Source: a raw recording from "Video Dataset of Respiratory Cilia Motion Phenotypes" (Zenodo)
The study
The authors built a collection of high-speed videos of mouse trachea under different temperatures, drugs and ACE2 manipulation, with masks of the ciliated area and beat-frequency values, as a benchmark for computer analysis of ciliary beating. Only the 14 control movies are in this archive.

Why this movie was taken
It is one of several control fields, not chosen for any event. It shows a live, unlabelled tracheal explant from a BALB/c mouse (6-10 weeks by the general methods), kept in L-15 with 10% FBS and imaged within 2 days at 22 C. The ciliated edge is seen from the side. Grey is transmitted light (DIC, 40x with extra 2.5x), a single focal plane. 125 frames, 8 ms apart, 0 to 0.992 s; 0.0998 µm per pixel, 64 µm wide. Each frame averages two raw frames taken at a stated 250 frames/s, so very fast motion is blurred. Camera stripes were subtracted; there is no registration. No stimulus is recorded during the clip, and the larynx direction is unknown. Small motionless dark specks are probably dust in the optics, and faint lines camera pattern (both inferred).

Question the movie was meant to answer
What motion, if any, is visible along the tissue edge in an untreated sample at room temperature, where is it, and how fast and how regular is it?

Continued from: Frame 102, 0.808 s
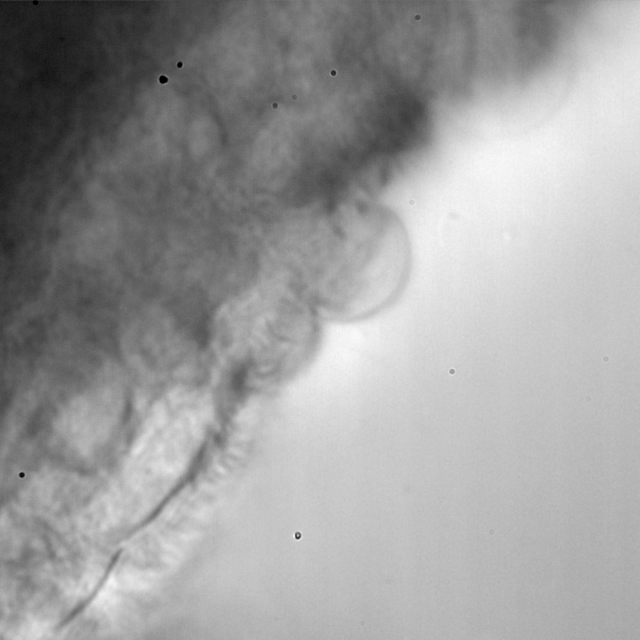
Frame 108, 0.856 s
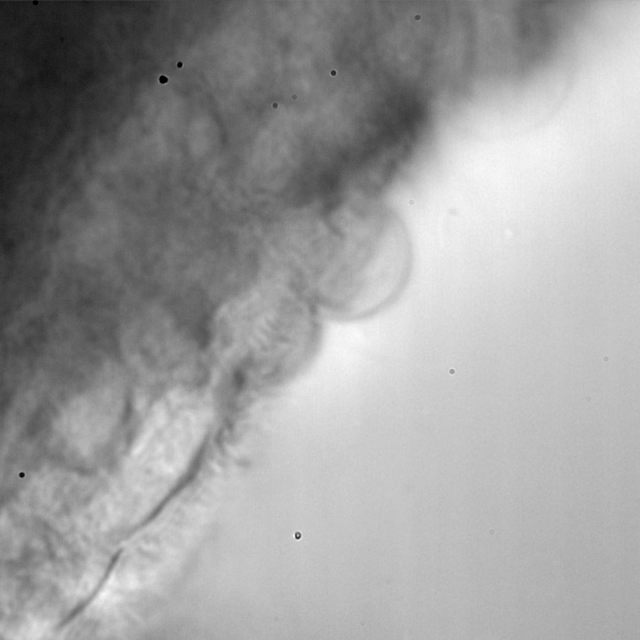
The cilia a few micrometres below the inner dome make another sweep. Short streaks near the apical border at 0.808 s become separate, outward-pointing shafts by 0.816 s. They lean and soften through 0.824-0.840 s, then one bundle reaches about 5 µm into the medium by 0.848-0.856 s, swinging toward the dome beside more tightly curled neighbours. Cilia only micrometres apart therefore hold different phases. Sweeps like this came near 0.072, 0.336 and 0.600 s, so they are about 256-264 ms apart, or 3.8 Hz, and the beat is fairly regular in timing.

Across the inner dome's face, fine parallel streaks sharpen from about 0.832 s. They look like a row of cilia, so this cell is more likely ciliated than I first allowed, though overlap from a neighbour at another depth remains possible.

Above the outer dome, the fingers bend over along the margin, which is again at its darkest, about 0.21 s after 0.648 s. That supports a beat near 4.6-4.8 Hz in this patch. Lumen specks shift only about 0.3-0.5 µm.

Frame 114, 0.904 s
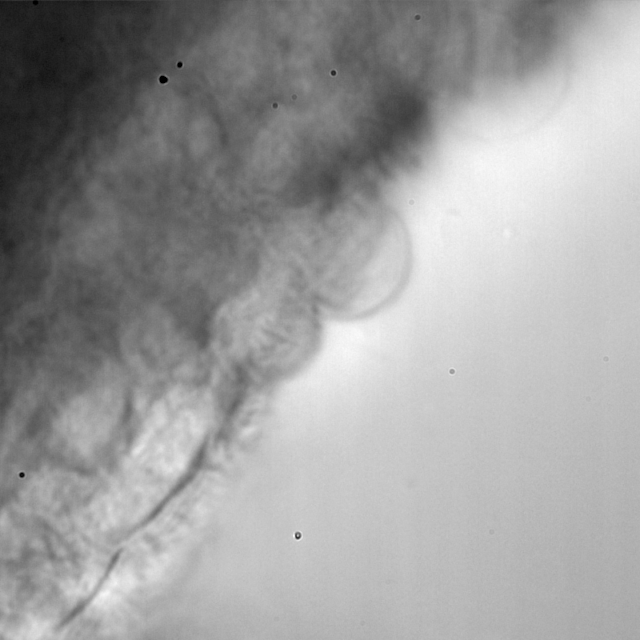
The cilia below the inner dome finish their sweep and start to re-form. The long bundle beside tightly hooked neighbours at 0.856 s is gone by about 0.872 s, leaving shorter streaks that lie closer to the apical border at 0.880 s. These soften through 0.888-0.896 s, and curved shafts reappear just under the dome by 0.904 s. The bundle therefore leaves its extended posture within about 16 ms, as fast as the sweep near 0.600 s, and the slower folding follows. This asymmetry fits a quick effective stroke toward the dome and a slower recovery close to the surface.

The dark patch at the dome's base, compact around 0.856-0.864 s, lengthens from 0.872 s into a nearly continuous band reaching the apical border by 0.904 s. It was also long after the sweep near 0.600 s, so it probably belongs to the same cycle. The fine streaks across the inner dome change clarity and angle, consistent with moving cilia.

Above the outer dome, a row of short fingers stands along the margin from about 0.872 s and remains at 0.904 s. The epithelium stays anchored, and lumen specks show no sustained flow.

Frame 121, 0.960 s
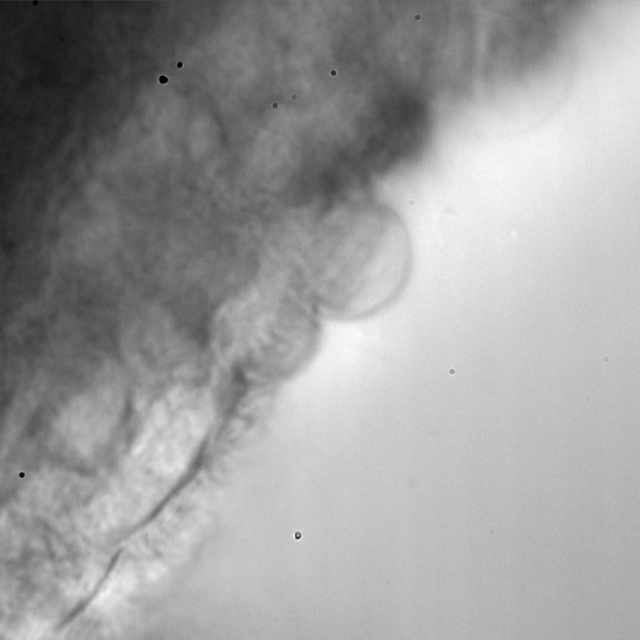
The cilia above the outer dome fold back again, and this patch now repeats well enough to time. Their fingers still project past the tissue margin through 0.928 s, but by 0.944-0.960 s the margin is smooth and the dome's upper rim lies bare. The last such smooth state was at about 0.736-0.760 s, so roughly 0.2 s separates the two, and these cilia beat at about 4.5-5 Hz. That is slightly faster than the cilia beside the inner dome, so the two groups probably keep their own time rather than sharing one rhythm.

At the inner dome's base, the darkest part of the band gathers at its upper end by 0.944-0.952 s. The streaks across the inner dome keep changing angle and clarity, consistent with cilia beating over or in front of that cell. Just below, distinct shafts at about 0.928 s become finer, curved streaks by 0.960 s.

The epithelium stays anchored. Two lumen specks move about 0.4-0.6 µm in nearly opposite directions, so the cilia's beating still shows no measurable steady transport.

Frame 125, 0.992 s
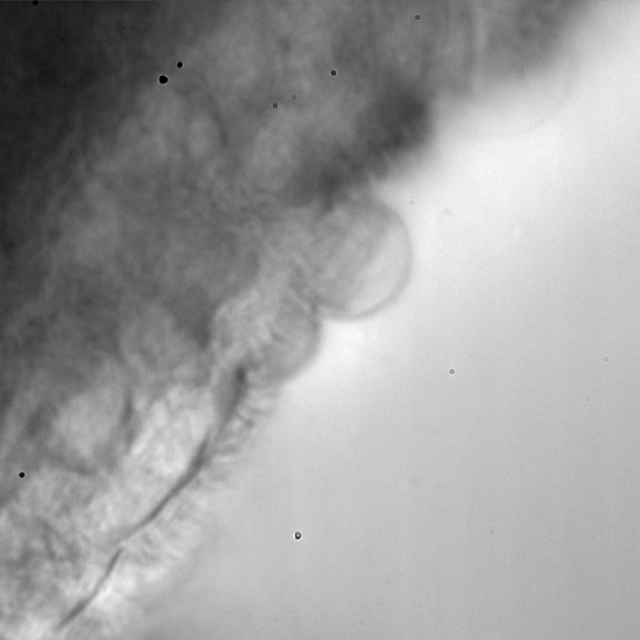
The cilia above the outer dome rise back into the lumen and begin another cycle. The margin, smooth at 0.960 s, carries short fingers again by about 0.976-0.992 s, just as fingers followed the smooth state of 0.752 s about 0.2 s earlier. Just below the inner dome, soft streaks separate into a comb of short, hooked shafts by 0.984-0.992 s, while shafts further down the border also become distinct, so the two stretches briefly show clear postures together.

Over the whole second, untreated cilia at 22 C beat at roughly 3.5-3.8 Hz beside the inner dome and 4.5-4.8 Hz further down the border and above the outer dome. Timing is fairly regular, but shapes and phase lags vary. That is well below the 12.6 Hz reported for mouse trachea at 22-24 C (PMC4199259), so these cilia may be slow at this edge after dissection. Quick sweeps far from the surface go toward the inner dome and slow drift near the surface goes away from it, so the effective stroke probably points toward the dome. A travelling metachronal wave is not shown. Lumen specks wander by up to about 2 µm without net transport.

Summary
Multiciliated cells line this tracheal edge, and dynein motors in their cilia slide microtubule doublets to bend each shaft. In life, the combined beat drives mucus along the airway. Without drug or stimulus, the cilia beat throughout the 0.992 s clip while the apical border stayed in place. Below the inner dome, a tuft curled against the surface near 0.112-0.184 s and again near 0.384-0.480 s, opened, then swept out into the medium near 0.072, 0.336, 0.600 and 0.856 s, about every 260 ms. In the sweep near 0.600 s the tips, some 5 µm out, moved toward the inner dome at roughly 140 µm/s, while features near the surface mostly drifted away from it at about 5-35 µm/s. The effective stroke of mouse tracheal cilia is the faster and higher one (PMC6197291), so here it probably points toward the inner dome. Above the outer dome, cilia folded back near 0.75 and 0.95 s and rose between. Neighbouring shafts often bent together, with shifting phase lags along the row; a travelling wave remains unidentified.

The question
Largely answered. The motion is ciliary beating, clear in the fringe below the inner dome, in its continuation down the border, and in a patch above the outer dome. Streaks over the inner dome also move, but their parent cell is uncertain. Further along the margin, beyond the outer patch, a dark, out-of-focus lobe under another faint bulge sways about once per 0.5 s; whether it is cilia or tugged tissue is unclear. Beside the inner dome the beat repeats every 260-290 ms (about 3.5-3.8 Hz); further down the border and above the outer dome it repeats every 210-230 ms (about 4.5-4.8 Hz). My running estimate of 14-18 Hz counted more than one clear posture per cycle. Timing is fairly regular over the three to four cycles each site completes, but exact shapes repeat only partly, and one second cannot fix small differences in rate. All rates rest on the stated 250 frames/s.

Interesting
First, these cilia are slow. Mouse trachea in similar medium averaged 12.6 Hz at 22-24 C and 7.3 Hz at 15 C (PMC4199259), and another control field of this archive repeats at about 5-7 Hz. Stress at a cut, blebbing edge or time in culture could explain this; an error in the time base could too. Confidence in the slow rhythm is high, in its cause low; a viability dye and repeat recordings soon after dissection would help.

Second, the outer dome kept a smooth, clear cap for the whole second beside beating cilia. It may be a dissection bleb, a bulging secretory cell or a cell being extruded. I am confident of the protrusion but not its cause; a membrane dye and longer imaging would separate these.

Third, two lumen specks near the outer dome moved largely in step, each about 2 µm from its start by 0.51-0.56 s, one mostly toward the tissue and one mostly along it, before returning part of the way. Their shared motion favours a slow surge of fluid over Brownian motion, but one also changed focus and neither shows steady transport. Tracking many beads before and after stopping the cilia would decide.

